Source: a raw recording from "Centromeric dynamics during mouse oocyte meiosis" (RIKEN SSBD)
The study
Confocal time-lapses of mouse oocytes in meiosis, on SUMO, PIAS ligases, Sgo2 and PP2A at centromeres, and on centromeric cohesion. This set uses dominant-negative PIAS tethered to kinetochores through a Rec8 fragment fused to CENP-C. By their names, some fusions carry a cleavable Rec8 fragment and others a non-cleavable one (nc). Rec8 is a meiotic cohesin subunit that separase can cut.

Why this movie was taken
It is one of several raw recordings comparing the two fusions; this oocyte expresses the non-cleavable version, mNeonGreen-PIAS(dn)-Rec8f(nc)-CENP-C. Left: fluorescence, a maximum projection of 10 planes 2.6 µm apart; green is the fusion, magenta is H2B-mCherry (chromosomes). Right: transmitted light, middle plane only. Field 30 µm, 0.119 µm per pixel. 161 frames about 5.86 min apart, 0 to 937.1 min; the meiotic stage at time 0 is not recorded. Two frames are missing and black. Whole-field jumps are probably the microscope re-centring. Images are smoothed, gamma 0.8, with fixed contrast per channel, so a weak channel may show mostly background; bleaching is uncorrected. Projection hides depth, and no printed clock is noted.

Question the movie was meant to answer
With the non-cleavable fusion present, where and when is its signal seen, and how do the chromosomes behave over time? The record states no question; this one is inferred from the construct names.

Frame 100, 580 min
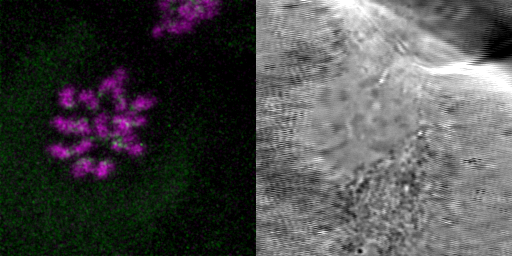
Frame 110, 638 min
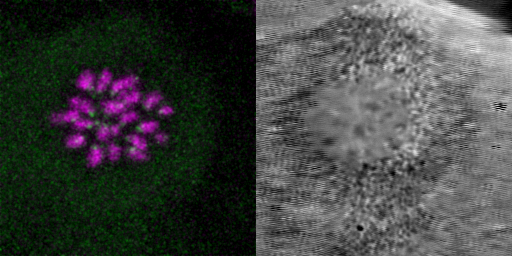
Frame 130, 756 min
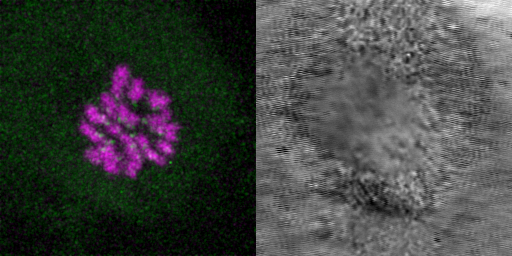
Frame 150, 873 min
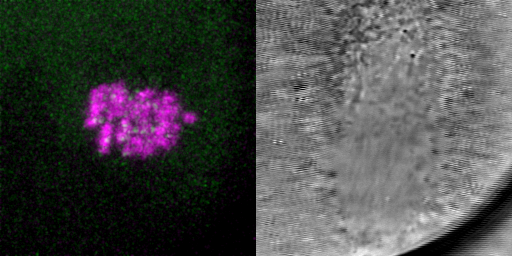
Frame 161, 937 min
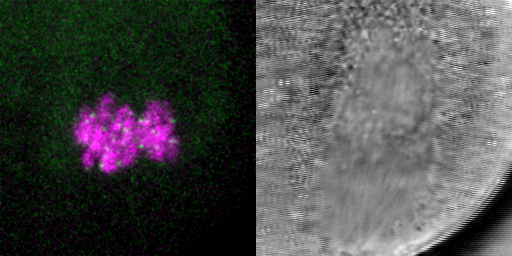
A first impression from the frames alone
Small bodies repeatedly stray from the same flank, as if one dyad had split early and never bi-oriented stably. The frames show small chromosome bodies on one flank well before the first clear excursion. Two lie at the rim by about 638 min, both stand off at 668–691 min, and one is isolated at 720 min. A small body then leaves or juts from the same end of the array at 773, 802, 855–873 and 879 min. Recurrence on one side, through the turn from rosette to side-on plate, suggests the same unit or pair rather than random ragged alignment. Single chromatids cannot bi-orient and would be expected to keep wandering (established). That the bodies are two sisters of one dyad is inference. It would mean locally lost centromeric cohesion, the property the study is about, while most dyads stay intact. A small dyad with weak attachment fits almost as well.

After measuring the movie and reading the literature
Half-size chromosome bodies stray in an egg cell
In one mouse egg cell, made to carry a protein meant to disturb centromere glue, two chromosome bodies with roughly half the usual DNA signal slip off one edge of the second-division array, probably because at least one chromosome came apart too early.

No available test can show that the two bodies are sisters: the stack is projected, centromere foci are too weak, and counting chromosomes gives 20-21, which does not decide. What follows is limited to one oocyte.

After meiosis I its chromosomes form a rosette, then a side-on plate. Detached half-size bodies appear in 16 of 57 frames. Two lie off the right rim at 638-715 min, 2.6-3.8 um apart in the 9 frames where both were measured; one reaches 9.5 um from the array centre while the other has returned. Bodies at the same end stray again near 800 and 880 min, with one exception at +52 degrees in frame 134. The observation stands.

In the rosette each body holds 0.28-0.53 of a mean dyad. The second-smallest body is at or below 0.55 in 12 of 15 frames, against 3 of 10 in cleavable L34, stable over nine segmentation settings. That control is weak: L34 resolved only about 14 bodies per frame, and frames are not independent. Among fully detached bodies, 1 of 20 in L34 is below 0.6, against 19 of 29 here. Later bodies here read 0.48-0.69, and the third smallest is 0.62 where chromosome 19 should leave one near 0.46, so one stray may be the chromosome 19 dyad. I put 70% on at least one single chromatid and 45% on two sisters.

Could the imaging have produced it? Field jumps, repeats and saturation no: positions are relative to the array and bodies are seen apart in consecutive frames. The size deficit partly yes: a maximum projection of 2.6 um planes under-reads thin or off-plane bodies, and gamma correction is approximate. A gap along the viewing axis is invisible, so bodies over the plate could be missed; the excerpt cannot follow identity through the turn to side view.

Half-size strays occur in 2 of 3 other measurable movies: L23 (non-cleavable, 36 of 48 frames) and L51 (cleavable, 38 of 57), but not L34 (cleavable, 0 of 60). In L51 only 38% of detached bodies are below 0.6. L17 and L14 could not be measured. The effect therefore does not sort by fusion, and no uninjected movie is available; the cause is untested.

Early sister separation after PIAS/SUMO perturbation is what the probable source, Ding et al. 2018, is cited for; I could not read it. The nearest paper opened, PMC8629431, filmed single chromatids after meiosis I by another manipulation. What is left is a mild example of a known phenotype.

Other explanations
(1) Chromosome 19 dyad plus one unrelated single chromatid: about 25%. For: a 0.46 body is expected in any set and no third one is found. Against: both bodies are alike and narrow. Not excluded.
(2) Two small whole dyads with weak attachment: about 20%. For: 2.6 um planes with maximum projection under-read thin or off-plane bodies; L34 also has a second body <=0.55 in 3 of 10 frames. Against: 12 of 15 frames here, and L34's detached bodies are mostly whole size (19 of 20 at or above 0.6).
(3) Fragment or debris: under 5%. Green is present on average and bodies rejoin the array.
(4) Ordinary raggedness alone: about 5%. L34 scatters early, then has 0 detached bodies in 60 frames.
Separate from these, on cause: handling, light damage or over-expression is as open as the tethered PIAS. Cleavable L51 has strays in more frames (38 of 57) than this oocyte (16 of 57), and no uninjected movie exists.

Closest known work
Nearest opened: PMC8629431 (passages). Same: live H2B-mCherry imaging in mouse oocytes, single chromatids formed after meiosis I. Differs: centromeric REC8 was cut by a targeted protease, not PIAS perturbed.
PMC12436617 (passages): single sister chromatids at metaphase II, by spreads, when separase is uninhibited; cites Ding 2018 for PIAS/SUMO.
PMC5454377 (passages): premature sister separation in MII eggs, 63% old against 8% young mice, fixed spreads, misalignment also scored.
PMC5612927 (abstract only): Mps1 and Sgo2 in cohesin protection.
Ding et al. 2018 (not opened, no PMC copy found): the probable source.
Left as new, if anything: repeated straying of two paired half-size bodies at one rim in 1 oocyte; the passages read do not describe it, but they were not read in full.

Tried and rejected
Body count, 20 or 21: undecided. Centromere foci per body: too noisy, only summed green used. Tracing back through anaphase I and interkinesis, frames 75-105: no clear lagging chromosome or split; small segments are already present in frames 97-108 (second smallest <=0.55 in 8 of 12), but cannot be tied to the strays. L17 ratios discarded, array off-field. The earlier statement that L34's smallest bodies match the chromosome-size list was dropped as support: L34 resolved only about 14 of 20 bodies. Linking rosette and plate-phase bodies: impossible in projection.

